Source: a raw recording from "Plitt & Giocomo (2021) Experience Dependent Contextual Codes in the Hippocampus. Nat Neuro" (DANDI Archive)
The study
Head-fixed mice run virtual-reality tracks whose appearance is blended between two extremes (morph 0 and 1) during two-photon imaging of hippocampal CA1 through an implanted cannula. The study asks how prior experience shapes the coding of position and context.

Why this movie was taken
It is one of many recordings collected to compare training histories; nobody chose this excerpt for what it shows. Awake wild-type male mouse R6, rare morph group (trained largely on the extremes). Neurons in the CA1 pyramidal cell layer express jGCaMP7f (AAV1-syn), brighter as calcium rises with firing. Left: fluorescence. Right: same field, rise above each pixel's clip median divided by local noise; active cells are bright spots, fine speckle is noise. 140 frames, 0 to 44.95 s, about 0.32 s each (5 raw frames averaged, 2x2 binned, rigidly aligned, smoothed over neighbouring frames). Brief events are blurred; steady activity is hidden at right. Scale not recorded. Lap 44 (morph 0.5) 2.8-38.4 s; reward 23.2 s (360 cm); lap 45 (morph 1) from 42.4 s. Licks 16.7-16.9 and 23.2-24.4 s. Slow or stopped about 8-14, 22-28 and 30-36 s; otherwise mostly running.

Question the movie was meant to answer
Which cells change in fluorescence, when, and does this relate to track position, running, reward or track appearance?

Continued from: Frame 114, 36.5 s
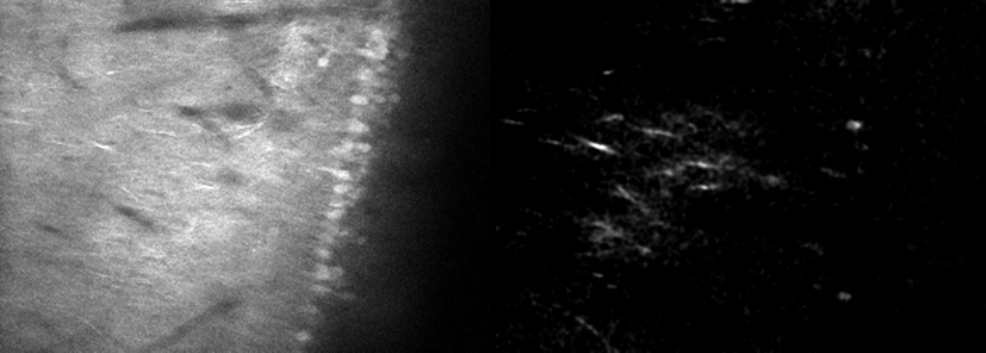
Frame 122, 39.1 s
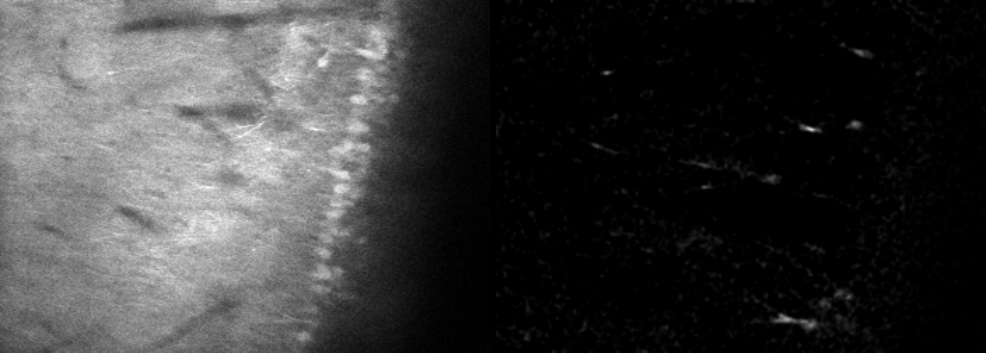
CA1 activity shifts from deep neuropil back to the pyramidal band as the mouse sets off and runs out of lap 44, which ends at 38.4 s. The lower neuropil patch peaks around 36.9-37.5 s, while the mouse has barely advanced, spreads into a haze nearer the band by 38.2 s, then largely collapses by 38.8 s with field-wide grain. Deep activity was also lost on setting off near 14 and 28 s, so this repeats. Shared input could end with the change of state, or movement could shift focus.

At the band, a process near the upper end, faint from 37.5 s, lengthens. A short process beside the small soma brightens sharply between 38.8 and 39.1 s, but the soma dims, so they may belong to different cells. Near the lower end, a process with a swollen band end appears by 38.8 s and strengthens. Both new processes are plain in raw fluorescence, probably dendrites carrying spikes. Each lies on the outline of a process active at 0-1 s, before lap 44, so activity tied to the lap boundary gains support; two passes remain weak evidence.

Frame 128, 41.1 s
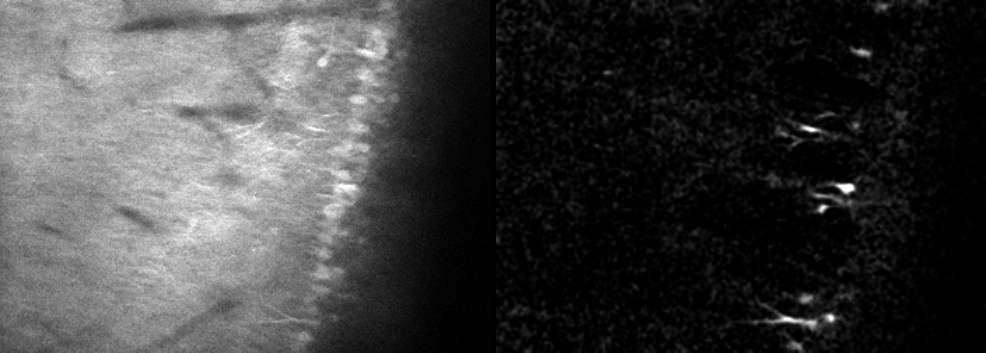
CA1's activity concentrates in the pyramidal layer as the mouse, between laps, nears the start of lap 45. A mid-band soma emerges faintly at 39.8 s, climbs to display ceiling by 40.7-41.1 s and brightens in raw fluorescence, suggesting repeated firing. Two short processes below it brighten too, the first from 39.5 s; they reach the band separately and may belong to neighbours.

At the lower end, the process is joined by a compact spot deeper in the band, probably a soma, from 40.7 s. The process led it by nearly two seconds, as it led by over a second before lap 44, so back-propagating spikes from that soma cannot explain its early signal. A separate neighbouring cell is the simplest reading; local dendritic input remains possible. Another soma appears just above from 40.1 s.

The mid-band soma and the lower process with its spot sit on the same outlines as those active before lap 44 and light in the same order, so they are almost certainly the same cells. Their activity is tied to the approach to a lap, through position, elapsed time or running. The track has not begun, so its appearance is not tested. The deep fibres fade, while field-wide grain returns by 41.1 s, so slight movement may contribute.

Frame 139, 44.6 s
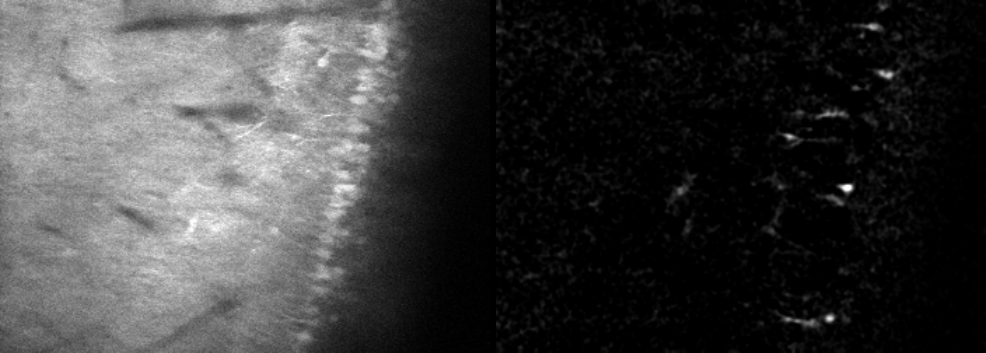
As lap 45 begins at 42.4 s, CA1 repeats nearly the same succession of cells that opened lap 44. At each moment from about 40 s onward, the active set most resembles that seen within about half a second of the same lag from lap 44's start, and the recurring cells keep their outlines.

The lower spot peaks near 42.4-42.7 s and the mid-band soma holds the display ceiling until about 43.3 s; both then shrink but remain bright at 44.6 s, while the process beneath the soma fades as calcium clears. The tip cell brightens from 43.3-43.7 s, about a second into the lap, as in lap 44, and the forked dendrite and the process above it strengthen again. The soma above the fork also climbs in raw fluorescence from about 43.3 s, scarcely visible at right because its long earlier activity raised its baseline. One soma-like signal below the tip, from 44.0 s, was at most faint in lap 44.

A shared order in morphs 0.5 and 1 suggests firing linked to the track's start in both. The mouse ran at a similar pace each time, so position, elapsed time and running stay confounded.

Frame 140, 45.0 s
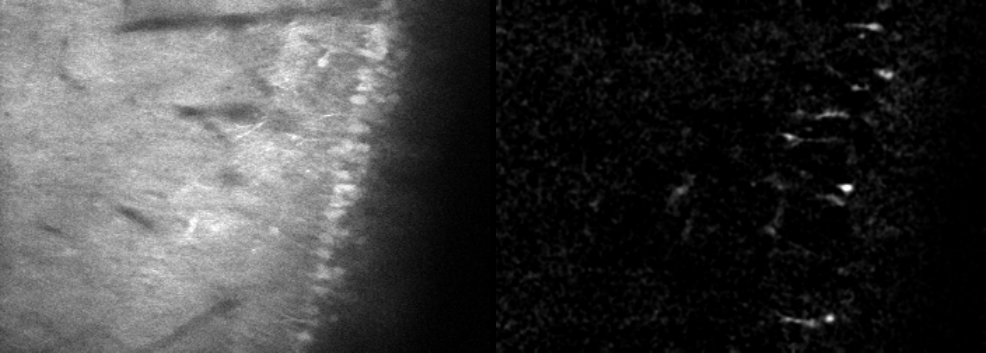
The CA1 cell that dominated early lap 44 is switching on again as the clip ends, about 2.6 s into lap 45. At right the soma above the forked dendrite is only a small mark just below the upper-tip signals, because its long earlier activity raised its baseline. In raw fluorescence, however, it has brightened by about a quarter since the lap began while the tissue around it stayed flat, much the same rise it had made at this time into lap 44.

Other cells barely change in this last third of a second. The mid-band soma keeps a bright core with its process beneath, the lower spot still stands out with its process, and the forked dendrite and the comb-like process above it hold their shape. Calcium from earlier firing probably lingers in them, because the smoothing blurs neighbouring frames. The soma-like signal near the upper tip stops rising.

The clip therefore ends with the sequence that opened lap 44 well under way again. Two passes with different morphs cannot separate position from running or show an effect of track appearance, but so close a repeat argues against random turnover.

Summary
CA1 pyramidal cells fire under entorhinal, CA3 and inhibitory input, and each burst admits calcium that brightens jGCaMP7f. Here small, changing sets of cells carried that signal. Around the start of lap 44, a lower-end process, a mid-band soma, a lower spot, a forked dendrite and a tip cell lit in turn. The soma above the fork then dominated, peaking near 9 s and declining slowly through the first stop. Several somata rose near 16-20 s; one mid-band cell stayed bright past the 23.2 s reward and faded over roughly 30-35 s. Beside it, branches probably of a neighbouring cell climbed from 24.6 to 29.1 s. Fine processes deep in the neuropil brightened at 9-13, 22-23, 26-29 and 31-38 s, mostly during slow periods. Around the start of lap 45 the opening sequence repeated in the same cells. Curved processes converging on active somata were probably their dendrites; small focal shifts may explain some fibre changes.

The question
Partly. The movie shows which cells change and when, but not what drives them. The best evidence for position coding is that at least a dozen cells and processes recur in nearly the same order relative to each lap start (0.6-5.5 and 39.1-45.0 s), including the soma above the fork. Two passes at similar pace cannot separate position from running or elapsed time. The mid-band cell bright at 25.2 s rose from 16.2 s, so reward did not start it, though anticipation might have. No soma clearly switched on by 24.6 s; the neighbour that rose afterwards could follow reward, licking or the stop. Deep neuropil activity (11.3, 27.2, 35.6 s) follows slowing and is gone soon after running resumes. Track appearance is barely tested: the shared opening suggests little difference between morphs 0.5 and 1, but morph 1 has under 3 s here.

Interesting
1. Deep neuropil processes brighten within about 1-4 s of slowing, in different places (11.3, 27.2, 35.6 s), and vanish soon after running resumes (14.6, 30.1, 38.8 s). Shared input during rest is possible. Far more processes brighten than dim and vessels stay unchanged, which favours activity; confidence is moderate, because focus may still shift and upper streaks at 5-7 s appeared while running. Test: add a calcium-insensitive red label and record local field potentials.

2. The lower-end process brightened one to two seconds before the spot at its band end on both approaches to a lap (1.0 then 3.2 s; 38.8 then 40.7 s). They are probably two neighbours with staggered fields; local dendritic input ahead of firing is less likely. The order is clear, the identity is not. Test: sparse labelling with fast two-plane imaging of soma and dendrite across many laps.

3. The soma above the forked dendrite dimmed steadily from about 9.5 s, several times more slowly than other cells, without a break when running resumed. It may keep firing at a falling rate while the mouse waits inside its field, as reported for place cells in immobile mice (PMC13400744). Slow decay is clear; continued firing is moderately likely. Test: deconvolve unsaturated traces and compare stops inside and outside its field.

